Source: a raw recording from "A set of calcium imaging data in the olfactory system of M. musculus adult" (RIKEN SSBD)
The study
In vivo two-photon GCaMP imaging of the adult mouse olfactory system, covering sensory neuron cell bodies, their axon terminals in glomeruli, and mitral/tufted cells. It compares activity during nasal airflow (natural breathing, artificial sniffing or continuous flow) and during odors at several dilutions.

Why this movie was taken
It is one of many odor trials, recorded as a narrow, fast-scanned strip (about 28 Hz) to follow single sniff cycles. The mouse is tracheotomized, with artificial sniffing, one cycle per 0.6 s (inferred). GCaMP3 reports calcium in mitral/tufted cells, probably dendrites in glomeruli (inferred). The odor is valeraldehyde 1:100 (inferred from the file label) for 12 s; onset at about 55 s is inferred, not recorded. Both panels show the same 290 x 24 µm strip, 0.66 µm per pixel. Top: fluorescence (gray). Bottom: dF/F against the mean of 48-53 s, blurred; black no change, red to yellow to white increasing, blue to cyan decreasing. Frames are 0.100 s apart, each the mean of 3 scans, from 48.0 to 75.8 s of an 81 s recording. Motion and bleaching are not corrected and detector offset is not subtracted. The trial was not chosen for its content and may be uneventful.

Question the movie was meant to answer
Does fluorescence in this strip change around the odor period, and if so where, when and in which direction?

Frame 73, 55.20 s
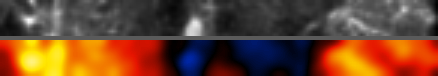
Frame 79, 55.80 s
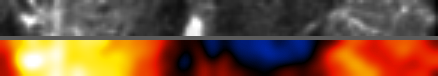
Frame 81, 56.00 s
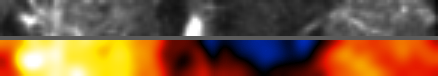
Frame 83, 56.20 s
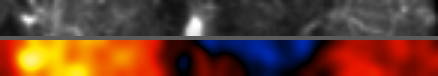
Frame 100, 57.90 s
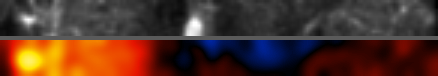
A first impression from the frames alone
Odor removes the airflow rhythm of one glomerulus-sized territory from the first odor sniff, while both neighbours are excited. Seen: before odor these tufts crest every 0.6 s. From 55.2 to 57.9 s they stay below their pre-odor mean, including when crests were due, while both flanks rise steeply. The loss is complete within the first odor sniff and is not deepest at the neighbours' peaks. Known: short-axon and periglomerular cells can inhibit tufts or sensory terminals, and odorants can antagonize receptors. Inference: the odor cancels a mechanical or airflow input to this glomerulus. The speed and lack of locking to the neighbours' peaks leave receptor antagonism or loss of sensory release as open as lateral inhibition of the tufts. The change is mainly missing crests, not a deep fall, so averaging over sniffs would understate it.

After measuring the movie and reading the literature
An odor quiets one glomerulus's sniff rhythm
In all four trials of one field and one odor, an odor that strongly excites the areas on both sides drops the calcium signal of the patch between them and shrinks its sniff-by-sniff rhythm to about a quarter to a third within one to two sniffs; part of the rhythm returns during the odor and all of it afterward.

Untested first: there was no blank-air trial, other odor, presynaptic imaging or block of inhibition. The cause therefore stays open, and so, strictly, does the odor itself against a change in flow.

Bulb output neurons are often active in step with sniffing without odor, because moving air drives sensory neurons (established). The middle patch is such a territory. Before odor it oscillates by about 10% at 1.66 Hz while the flanks barely do.

At odor onset the left flank rises at 55.1 s. The patch's next crest, due at 55.45 s, is missing: amplitude -0.4 points against 17.8 +/- 2.4 before. Fluorescence settles near -20%, below the earlier troughs, and no frame from 55.8 to 67.0 s exceeds the pre-odor mean. Trials 26, 27 and 29 agree, with first crests of 0.2, 5.5 and 3.7 points against 19-25. In 4 of 4 trials, odor cycles 2-4 have a smaller range than every sham window before or after.

Several results limit the reader's wording. The first odor cycle alone does not pass the range test in 3 of 4 trials, since its falling baseline adds range. The rhythm is reduced to 22-33% early and recovers to 44-71% late in the odor, so it is not removed. Columns near x 220 are not suppressed in 3 of 4 trials; the core common to all is about 40 um. Trial 29 has three frames above baseline. The level overshoots after odor in 4 of 4 trials, but larger cycles appear in only one and flank glow may contribute.

Position does not explain it. Zero-shift frames show -20.1% in 28 and -18.4% in 27; trials 26 and 29 moved too much for that test. Texture persists (r 0.92-0.97), and recovery comes without return of position. The residual rhythm keeps its phase within 10-19 degrees. Three-scan averaging preserves a 0.6 s rhythm and cannot create its loss.

The reader's speed argument does not discriminate: the flanks begin 0.3-0.4 s before the missing crest. Correlations with the flanks are inconsistent. Published dual imaging ties suppressed mitral/tufted calcium mostly to reduced glutamate (PMC8059884). I put reduced drive at about 0.50 and direct lateral inhibition at about 0.40 (inference).

Suppression of ongoing output activity by odor is well documented. What is left is a clear single-patch time course, four trials of one field, perhaps already plotted in the unread source paper.

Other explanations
1. Direct lateral inhibition of the tufts, about 0.40. For: both flanks are strongly excited; the left flank rises 0.3-0.4 s before the missing crest, and the flanks' odor peaks lead the patch's usual crest by about 45-91 degrees (75-150 ms), so there is time; slow correlation with the left flank is negative in 2 trials (-0.36, -0.54). Against, weakly: correlation is +0.12 and +0.17 in the other 2; the right flank adapts from +41% to +9% while the patch stays low; the patch recovers while the left flank is still 46-121% up, though indicator decay blurs this.

2. Phase shift instead of suppression, below 0.05. Against: mean falls, residual phase nearly unchanged.

3. Motion or focus loss, about 0.04. For: trial 29 moves up to 6 px at odor onset and texture r drops to 0.917; trial 26 moves too. Against: zero-shift frames in 27 and 28 show the same fall, and recovery at offset occurs without return of position.

4. Valve or flow change, about 0.08. For: no blank trial. Against: the frequency is unchanged and the flanks follow it strongly, so pulsed airflow continues; a change in flow amplitude is not excluded.

5. Hemodynamics or bleaching, below 0.02: subsecond onset and recovery.

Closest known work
PMC8059884 (opened): nearest. Same: suppressive mitral/tufted glomerular calcium responses to odor. They usually come with lowered glutamate; rare under anesthesia (1.8% of glomerulus-odor pairs), 21% awake. Differs: in the passages read, no airflow rhythm followed from before odor into loss, partial return and recovery. What is left as new is only that single-trial time course in one patch, and it may be in the unread source paper.
PMC6597857 (opened): inhalation-linked suppression under artificial inhalation, 9% of mitral and 2% of superficial tufted cell-odor pairs; detection depends on baseline. Differs: single-inhalation averages.
PMC7378796 (opened): no-odor sniff locking and inhibitory odor responses. Differs: patch-clamp for odor responses.
PMC3027679 (opened): rat; nasal airflow alone gives respiration-locked firing. Differs: units and LFP.
PMC13116878 (opened): glomerulus-specific basal activity partly driven by airflow, said to permit graded decreases to odor. Differs: slow ratio imaging, awake.
PMC11908152 (opened): suppressed alongside excited mitral/tufted glomeruli, modelled by interglomerular inhibition. Differs: concentration series, awake.
PMC7335155 (opened): odorant antagonism in sensory neurons. Differs: mixtures, not airflow activity.
Not available: Inagaki 2020 Cell Reports, Economo 2016 Neuron (citations only).

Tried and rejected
Focus or motion: unlikely as the cause (registration, zero-shift frames, texture, offset behaviour), with the zero-shift test unavailable in 26 and 29. Bleed-in from flanks cancelling the rhythm: unlikely because the loss is strongest at the patch centre (x 265, movie 28: 12.1% to 3.8%). Phase shift: rejected (a check's odor and post-odor phases looked late because of a small frequency error, corrected by a joint fit). Tracking of either flank's strength: inconsistent, -0.54 to +0.19. A true rebound of the rhythm: not established, since cycle size exceeded the pre-odor maximum in 1 of 4 trials and flank glow may contribute.
Processing: each frame averages 3 scans (0.1 s); a 0.6 s rhythm survives this, as seen before and after odor, so averaging could not create the loss. The display's blur and color scale were avoided by using the gray panel, itself lightly smoothed. Background and detector offset are not subtracted, so percentages are probably underestimates. The excerpt omits the first 48 s. One plane only. Last paper search was refused at the limit.

